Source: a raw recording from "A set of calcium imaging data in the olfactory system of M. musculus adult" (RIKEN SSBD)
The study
In vivo two-photon GCaMP imaging of sensory neurons, their axon terminals in olfactory bulb glomeruli, and mitral/tufted cells, comparing activity during nasal airflow and during odors at several dilutions.

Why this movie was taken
It is one trial of a concentration series with acetophenone, guaiacol and a blank; at 1:8100 it is the most dilute acetophenone trial listed here. The mouse is living and tracheotomized, with artificial sniffing at one cycle per 0.6 s (inferred). GCaMP3 (brighter when calcium rises) is in mitral/tufted cells, probably dendrites in glomeruli (inferred). Odor name and dilution come from the file label. Stimulus times were not recorded; odor onset at about 55 s is inferred from sampled trials of the series, and the offset is not given. Both panels show the same 453 x 24 µm strip, 0.66 µm per pixel. Top: fluorescence in gray. Bottom: dF/F against the mean of 48-53 s: black no change, red +30%, yellow +80%, white +150% or more, blue -25%, cyan -50%; blurred by 4 µm, detector offset not subtracted. 214 frames, 0.103 s apart, each the mean of 3 scans, cover 48.0-69.9 s of a 73 s recording. No motion or bleaching correction, so tissue shifts or fading could look like signal changes.

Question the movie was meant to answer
Does fluorescence along the strip change during the trial, and if so where, when and in which direction?

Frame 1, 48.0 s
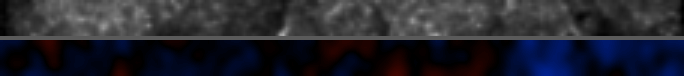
Mitral and tufted cells, the olfactory bulb's output neurons, fill this strip with fine, mottled GCaMP3-labelled processes, probably their apical dendritic tufts. Brighter patches tens of micrometres wide, separated by darker gaps, probably correspond to neighbouring glomeruli, though resting brightness reflects indicator expression as well as calcium. In the mouse, sensory neurons expressing the same odorant receptor converge on a glomerulus and release glutamate onto these tufts; depolarization and spikes that spread back into the dendrites admit calcium, while periglomerular and granule cells provide inhibition. Each glomerulus can therefore be excited, suppressed or left alone by an odor. Airflow alone can also drive the pathway, since many sensory neurons respond to mechanical stimulation, so artificial sniffing may impose a 0.6 s rhythm. The experiment asks whether very dilute acetophenone adds anything to that background.

About 7 s before the inferred odor onset, the tufts are near their resting average. Calcium signal is slightly high in small central patches, but about 5-10% lower, locally nearly 15%, across a broad stretch of neighbouring tufts toward one end. That regional dip is probably a trough of sniff-coupled or spontaneous activity, although tissue movement could also cause it; one frame cannot distinguish these.

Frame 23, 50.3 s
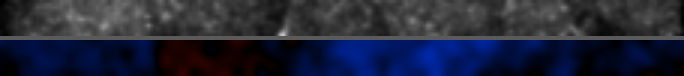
Before the inferred odor onset, mitral and tufted tufts are already fluctuating in blocks that probably correspond to glomeruli. The block at one end and the broad central stretch rise together near 48.7 and 49.9 s and sit below rest near 48.4, 49.1 and 50.3 s, while the block between them peaks about 0.2 s later and so is often high when they are low. The repeats fit a 0.6 s cycle, so airflow is probably driving the blocks at different phases. Differences in sensory input timing and local inhibition could set those phases, but the movie shows neither.

The calcium changes stop at the same borders as the resting patches and landmarks hold their position, which argues against sideways tissue movement, though focus shifts remain possible. The dip seen at 48.0 s had already reversed by 48.2 s, so it was a trough. The opposite end's inner neighbour peaks once per cycle too, about 0.1 s after the central stretch, but its peaks vary from about 20% at 48.9 s to 9% at 50.1 s: the timing is regular, the strength is not. Any odor response must therefore stand out from this cycling, and the widespread low at 50.3 s is not suppression.

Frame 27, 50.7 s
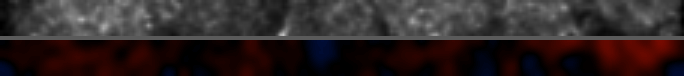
The mitral and tufted tufts go through most of one probable sniff cycle here, still before the inferred odor onset, and glomerulus-sized blocks take their turns at different times. Calcium in the first end block and the central stretch climbs from below rest to modestly above it by 50.5 s, holds at 50.6 s and is fading by 50.7 s. The block between them falls below rest over 50.5-50.6 s and then recovers. At the opposite end, the tufts stay low at 50.5 s, rise by 50.6 s and are strongest now, while their inner neighbour only returns to about rest.

This lag of roughly 0.1-0.2 s skips across blocks, so it is not a wave spreading along the tissue. Each glomerulus probably follows its own airflow-driven input and local inhibition, smoothed by GCaMP3's slow kinetics. The staggered timing also makes a single focus shift less likely, and the late peak remains baseline activity.

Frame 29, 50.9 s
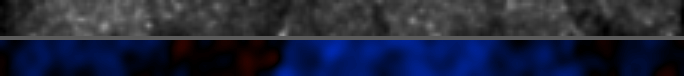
The mitral and tufted tufts enter the low phase of the probable sniff cycle, with calcium falling in the same staggered order in which it rose. In the first end block and the central stretch, it is below rest by 50.8 s; by 50.9 s the central tufts are lowest, about 10% down. At the opposite end, the tufts lose their late peak and settle near or just below rest, while their inner neighbour dips only by 50.9 s. The block between the early pair stays patchily at or slightly above rest, again out of step.

This low comes about 0.6 s after the one at 50.3 s, supporting an airflow rhythm. As input wanes, pumps and exchangers probably clear dendritic calcium, perhaps helped by local inhibition. A fall spread over about 0.3 s is within GCaMP3's reach, since at 37 °C the indicator releases calcium at about 5 per second, a half-time near 0.13 s [PMC4630588], so tissue motion is not needed to explain it, although a small focus shift cannot be excluded. Because rest is an average over peaks and troughs, this is not evidence of active suppression.

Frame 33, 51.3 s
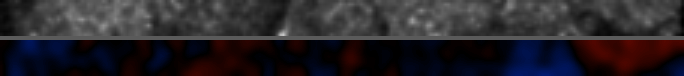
Another probable sniff cycle, still before the inferred odor onset, drives the mitral and tufted tufts in the same order as the last. After calcium sits near or below rest almost everywhere at 51.0 s, the first end block and central stretch rise within one frame, while the block between them falls. By 51.3 s the early pair has returned to about rest or below, the block between has recovered to patchily above it, and the opposite end is at its peak, about 0.6 s after its previous one.

This repeated lag suggests that each glomerulus keeps a preferred airflow phase, probably set by its sensory input and local inhibition. The central stretch probably contains two glomeruli: across a dark gap, one half rises clearly while the other barely exceeds rest.

The tufts between the central stretch and the opposite end stay low throughout 51.0-51.3 s. Lateral inhibition could contribute, but weak or later input, or a focus shift, would look similar.

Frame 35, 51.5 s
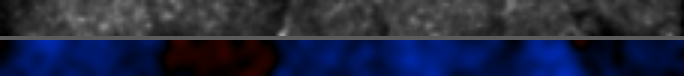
The mitral and tufted tufts return to the low phase of the probable sniff cycle about 0.6 s after the last one, still before odor onset. From near rest, calcium signal in the first end block and central stretch falls by 51.4 s and further by 51.5 s, to about 10% below rest. The opposite end loses its peak over the same two frames, and its inner neighbour, already low, sinks a little more.

The block between the early pair does the reverse: its patchy signal becomes a coherent rise of about 5% at 51.4 s, bounded by its neighbours, then begins to fade. Its peak comes just after the opposite end's, making it probably a late-phase glomerulus. In other mouse work, tufted cells tend to fire earlier in the sniff than mitral cells, and greater inhibition of mitral cells is thought to contribute [PMC7378796]; cell type cannot be told here.

These opposing changes argue against uniform dimming, though a tilted focus shift could still contribute.

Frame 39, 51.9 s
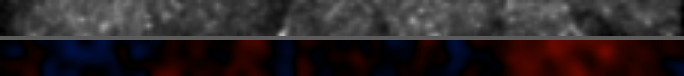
The mitral and tufted tufts go through another probable sniff cycle before odor onset, and a block whose peaks had dwindled since 49 s now joins fully again. Calcium in the first end block and central stretch recovers from the trough to about rest by 51.6 s and peaks together at 51.7 s, roughly 5-10% above rest, then fades over two frames. The block between them falls as they rise and is patchily above rest again by 51.9 s.

The opposite end peaks at 51.8-51.9 s, again about 0.6 s after its last peak. Its inner neighbour, low throughout the previous cycle, is still in its trough at 51.6 s, then climbs to its own peak of about 8% alongside the end block. It therefore probably receives late-phase input whose strength varies from sniff to sniff, making steady lateral suppression less likely; a variable focus shift could mimic this.

Both halves of the central stretch also rise clearly this time, so their earlier difference is weak evidence for two glomeruli.

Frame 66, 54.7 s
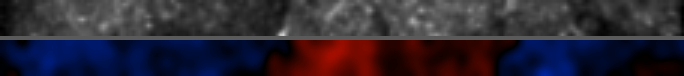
The mitral and tufted tufts remain sniff-driven just before the inferred odor onset, peaking every 0.6 s, but glomerulus-sized blocks now drift apart in strength. The far central half strengthens cycle by cycle, its peaks growing from about 10% above rest at 52.3 s to about 19% at 54.2 and 54.8 s. Its partner across the dark gap keeps peaking in step at only 6-11% and dips further, so at 53.8 s one half is slightly above rest while the other is below. This strengthens the case for two glomeruli.

The first end block also keeps its rhythm in step with them, but the whole cycle sinks until even its peaks lie about 3-5% below rest and its troughs reach 13%. It has not lost its timing; weaker tonic input, stronger local inhibition or slow fading of its signal could lower its level. The opposite end's inner neighbour stays late-phase and variable, with peaks of about 10% at 53.1 s and 18% at 53.7 s, low again at 54.7 s. These are slow changes in airflow-driven activity; an odor response is not yet supported.

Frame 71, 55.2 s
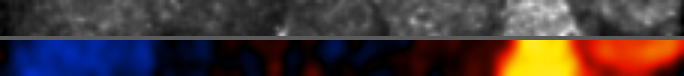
Two neighbouring groups of mitral and tufted tufts now respond far more strongly than in any earlier cycle, probably because acetophenone has arrived. In the opposite end's inner neighbour, calcium signal climbs to about 12% above rest by 55.1 s, then jumps to roughly 80-90% one frame later; the end block reaches about 40%. In the blank trial of this series neither block rises at this time, which supports an odor response. Both rises fill their blocks and stop at their borders while landmarks hold position, which disfavours tissue movement. Probably these glomeruli receive sensory neurons sensitive enough to detect the odor at this dilution, whose glutamate release drives dendritic depolarization and spikes.

The jump comes about 0.3 s after the small late-phase rise at 54.9 s, ahead of the next expected at 55.5 s. In other mouse work, effective odors advance mitral cell firing within the sniff [PMC7378796], which would fit.

The far central half merely fades from its earlier peak to about rest, and the near half makes only a small sniff-like rise. The first end block sinks to about 13% below rest, but it was falling before the jump, so odor-evoked inhibition is not yet shown.

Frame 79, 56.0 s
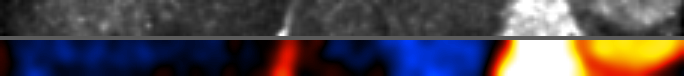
The acetophenone-responsive mitral and tufted tufts build a sustained response while a neighbouring glomerulus becomes suppressed. In the strongest glomerulus, calcium signal exceeds 150% above rest by 55.5 s and stays there; the end block pulses, reaching about 75% at 55.4 s, 58% at 55.6 s and 84% at 55.9 s. Probably each sniff renews sensory input before GCaMP3 decays.

The central half nearest the responder falls from 55.3 s to 15-20% below rest by 55.9-56.0 s, when its rhythm predicted a peak. In the blank trial the same tufts instead rise to about 45% at this time, so this loss accompanies the odor. Lateral inhibition could explain it, as could reduced receptor-neuron input: in other mouse work, suppressed mitral/tufted calcium nearly always went with reduced glutamate [PMC8059884]. Glow from the responder would brighten it instead.

The far central half and first end block also miss the peak expected at 55.3 s, staying near 0-7% and 8-14% low, so airflow drive weakens more widely. A thin process at a block border rises about 25%, locally 40%, perhaps a dendrite of an odor-driven cell; the block beside it makes only a sniff-sized rise.

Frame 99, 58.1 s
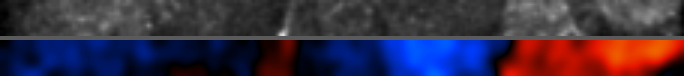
The mitral and tufted tufts in the strongest acetophenone responder are losing their response while the adjacent end block largely keeps its own. The strong glomerulus falls in sniff-sized steps from above 150% over rest to about 90% at 56.8 s, rebounds to 118% at 57.1 s and 70% at 57.7 s, and is near 20% by 58.1 s. The end block pulses every 0.6 s between about 40% and 80%. Both peak about 0.15 s earlier in the sniff than before odor, as expected if stronger input fires mitral cells sooner. Receptor-neuron adaptation, presynaptic inhibition of their terminals or local inhibition of the tufts could explain the decline. The end block's persistence disfavours simple odor removal.

The central half next to the responder deepens to about 24% below rest and loses its rhythm almost completely, for more than four sniff cycles. This is no longer a sniff trough; lasting inhibition or lost airflow drive remain the candidates.

The far central half, first end block and block between still cycle, but the far half and the block between swing less than half as much as before odor. The thin process pulses with the sniff and fades to about 10%.

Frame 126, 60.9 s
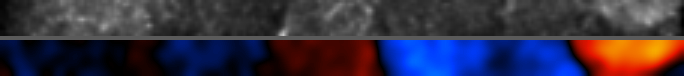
The strongest acetophenone responder switches from excitation to suppression while its end-block neighbour keeps responding. Calcium in its mitral and tufted tufts falls from about 20% above rest to rest at 58.6 s, is below it from 58.7 s, and settles roughly 15-20% below from 59.2 s, without a visible sniff rhythm. Adaptation alone could return the tufts to rest; this undershoot probably needs local inhibition, afterhyperpolarization, or input weakened so far that airflow drive is lost too.

The end block still pulses with every sniff, from about 30-40% in troughs to peaks that decline only from 75% to 63%, so general fading or simple odor removal fits poorly.

The central half beside the former responder remains about 25% low and flat, so its suppression does not need that glomerulus's ongoing excitation; the end block or unseen glomeruli could sustain it, or its own sensory input may be reduced. The other central half also follows every sniff, and its peaks grow from about 3% to 9-12% by 60.2-60.9 s. Airflow therefore still drives it and its partial weakening is lifting, while the block between stays nearly flat and slightly low.

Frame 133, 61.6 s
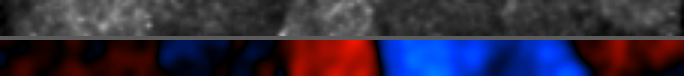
Several glomeruli change within one sniff cycle, as if the stimulus had just ended about 6 s after onset. The mitral and tufted tufts of the first end block and far central half dip through 61.1-61.2 s, then jump by 61.4-61.5 s to about 10% and 30% above rest, on the beat of their earlier rhythm. In the blank trial the first end block also jumps at 61.4 s, suggesting a switch in the delivered air; the far half rises this strongly only in the acetophenone trials examined. Release from odor-evoked suppression, or a rebound in its sensory input, probably adds to the far half's peak. The block between stays slightly low, so this is not general brightening.

The acetophenone-responsive end block collapses at the same time: from about 50% above rest to 20% at 61.1-61.2 s, with a sniff peak of only 32% at 61.4 s, half the previous one, then about 10%. Odor removal is the simplest reading, though adaptation may contribute.

The near central half and former responder stay about 27% and 20% low with no visible rhythm beside these cycling neighbours. Their tufts have probably lost effective airflow drive, through weaker receptor input or sustained inhibition.

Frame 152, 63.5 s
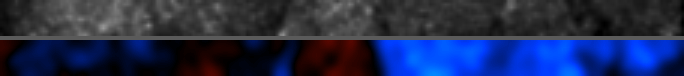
The last acetophenone-excited glomerulus now turns over into suppression. Calcium in the end block's mitral and tufted tufts crosses rest at 61.7-61.8 s, is about 15% below it by 62.2 s and about 20% below by 63.2-63.5 s, leaving only a thin strand near rest. It crosses rest about 3 s after the former responder did. Its collapse began in the same sniff as the abrupt change in other blocks near 61.3 s, so it probably lost its odor input, whereas the former responder faded while the odor was probably still present. The undershoot in both suggests receptor-neuron depression, afterhyperpolarization or local inhibition left behind by strong activity.

Meanwhile the far central half cycles every 0.6 s, from about 10% above rest to peaks of 31% at 62.0 s, 37% at 62.6 s and 29% at 63.2 s. Its swings are about as large as just before odor, but its mean is clearly higher. The first end block moves with it, from about +14% to slightly below rest, so airflow evidently continues.

The near central half and former responder stay 20-30% low and nearly flat, so their drive is probably blocked or weakened locally. The sharp border between cycling and silent tufts makes a shared focus shift unlikely.

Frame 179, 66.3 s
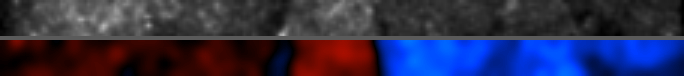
The mitral and tufted tufts have split into two lasting states: airflow still drives one side, while the other stays suppressed. The far central half peaks every 0.6 s at about 20% above rest and falls to 0-5% between, so its raised level after 61.4 s is settling back. The first end block follows it, from roughly 8% below to 9% above rest. The block between regains its own rhythm, weak since odor onset, and now swings to about 10% above rest, peaking about 0.2 s after them as it did before odor. Its drive has therefore recovered without losing its phase.

The near central half, former responder and end block hold about 22-28% below rest without recovering. Lasting local inhibition or depressed sensory input could explain this; uniform fading would have lowered the cycling tufts too, and the blank trial shows no such silent blocks. GCaMP3 reports poorly at low calcium, so their flatness does not prove that input has stopped.

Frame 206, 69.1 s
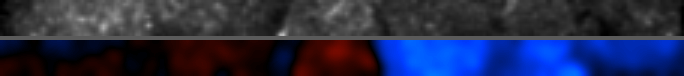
The mitral and tufted tufts keep their two states almost to the end of the trial, but one suppressed block starts to recover. On the airflow-driven side, the far central half falls from about 20% above rest to rest or just below at 67.7 s, then is back near 18% by 68.7 s. That low and high fit the 0.6 s cycle counted from 61.4 s. The first end block cycles with it, and the block between peaks about 0.2 s later, now reaching up to 16% above rest, so the pre-odor phase difference survives.

The near central half and former responder stay about 28% and 25% below rest without a clear rhythm, the near central half for nearly 14 s and the former responder for about 10 s. The end block instead lifts step by step: from about 22% below rest at 66.4 s, it regains small sniff peaks that reach 18%, 15%, 12% and 10% below by 68.7 s. Its drive is probably returning. Such long suppression probably reflects persistent local inhibition or lasting receptor-neuron depression. Drops this deep, about twice the pre-odor sniff troughs, also suggest that pre-odor "rest" included substantial airflow-driven calcium, now lost.

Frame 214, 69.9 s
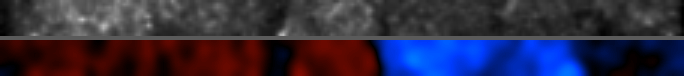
The end block's mitral and tufted tufts escape suppression further and respond clearly to airflow again. From about 17% below rest at 69.1 s, calcium signal rises to about 5% below at 69.3 s, sinks back to 15% below over 69.5-69.6 s, then comes within about 3% of rest by 69.8-69.9 s. The two rises are 0.6 s apart and coincide, within a frame, with peaks in the far central half and first end block; before odor, this block peaked slightly later. Waning local inhibition or recovering receptor-neuron input could restore its drive, and a focus shift may add to it.

The block between still peaks later, at 69.4 s, preserving a phase lag. The near central half and former responder remain about 22-28% low and nearly flat. Release is therefore glomerulus-specific: the block with the longer excitation and later suppression recovers first. That argues against a single inhibitory signal lifting everywhere at once.

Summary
Mitral and tufted cells probably receive airflow- and odor-driven glutamate from sensory neurons in each glomerulus, shaped by local inhibition; GCaMP3 reports the resulting calcium. From 48 to about 54.9 s, glomerulus-sized blocks of tufts fluctuate with a 0.6 s rhythm, probably the sniff, each at its own phase. Near the inferred odor onset, two neighbouring blocks respond strongly: the end block's inner neighbour jumps to 80-90% above rest at 55.2 s and passes 150% by 55.5 s, while the end block pulses to about 84% by 55.9 s. The near central half loses its rhythm and is suppressed from about 55.5 s; the far central half and the block between cycle more weakly. The strong responder fades to rest by 58.6 s and settles 15-20% below from 59.2 s. Near 61.3 s several blocks change within one sniff: the end block's response collapses, crossing rest at 61.8 s, while the far central half rises to peaks of 30-37%. The first end block, far half and block between then keep cycling. By 69.9 s the end block is near rest, but the former responder and near central half remain 22-28% low.

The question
Yes, fluorescence changes, in both directions and glomerulus by glomerulus. It rises in the end block and its inner neighbour (55.2, 55.5, 56.0 s), falls lastingly in the near central half (56.0-69.9 s), and later falls below rest in both excited blocks (60.9, 63.5 s). Elsewhere, airflow-like cycling continues, weakened from about 55.3 s in the far central half and block between and stronger again later (61.6, 66.3 s). Sharp borders, opposite changes in neighbouring blocks and landmarks that hold still argue against bleaching or movement; a local focus shift is not fully excluded. The series supports acetophenone as the cause: in the blank neither excited block rises and the near central half is excited rather than silenced, while at 1:300 and 1:100 the same two blocks are excited and the same half suppressed. Why the blank excites that half is unknown; residual odor or a change in airflow could do it. The shared change near 61.3 s, also present in the blank's first end block, suggests a stimulus of about 6 s. These are single trials, and onset and offset are inferred.

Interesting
1. The strongest responder flips to suppression while the odor is probably still on, about 3 s before the end block, yet the end block recovers first. In the 1:300 and 1:100 trials the strong response fades below 20% about 1 s sooner, as faster adaptation at higher concentration would predict. In other mice, glutamate input to these tufts also adapts more often than it facilitates across sniffs [PMC8059884]. The sequence is clear, the cause uncertain. Imaging sensory terminals alongside tufts, with GABA receptors blocked locally, would separate receptor-neuron from bulb mechanisms.

2. The near central half falls silent for nearly 14 s while the far half, across a dark gap, is only weakened and then rises above its pre-odor level near 61.3 s, as it also does at 1:300 and 1:100 but not in the blank. Lateral inhibition is one explanation. But strong lateral inhibition between glomeruli is sparse in mouse bulb [PMC6367436], and suppressed tufts usually receive less glutamate [PMC8059884], so odor may instead silence their sensory input. I am confident of the split, not of the mechanism. Glutamate imaging in these glomeruli, and silencing short-axon cells, would test it.

3. Both odor-excited blocks peak about 0.15 s earlier in the sniff during odor than before it, over at least four cycles. That resembles the phase advance known for mitral cells [PMC7378796], though a faster calcium rise under strong drive could also shift the peak. Recording sniff and valve times with a faster indicator would test it.

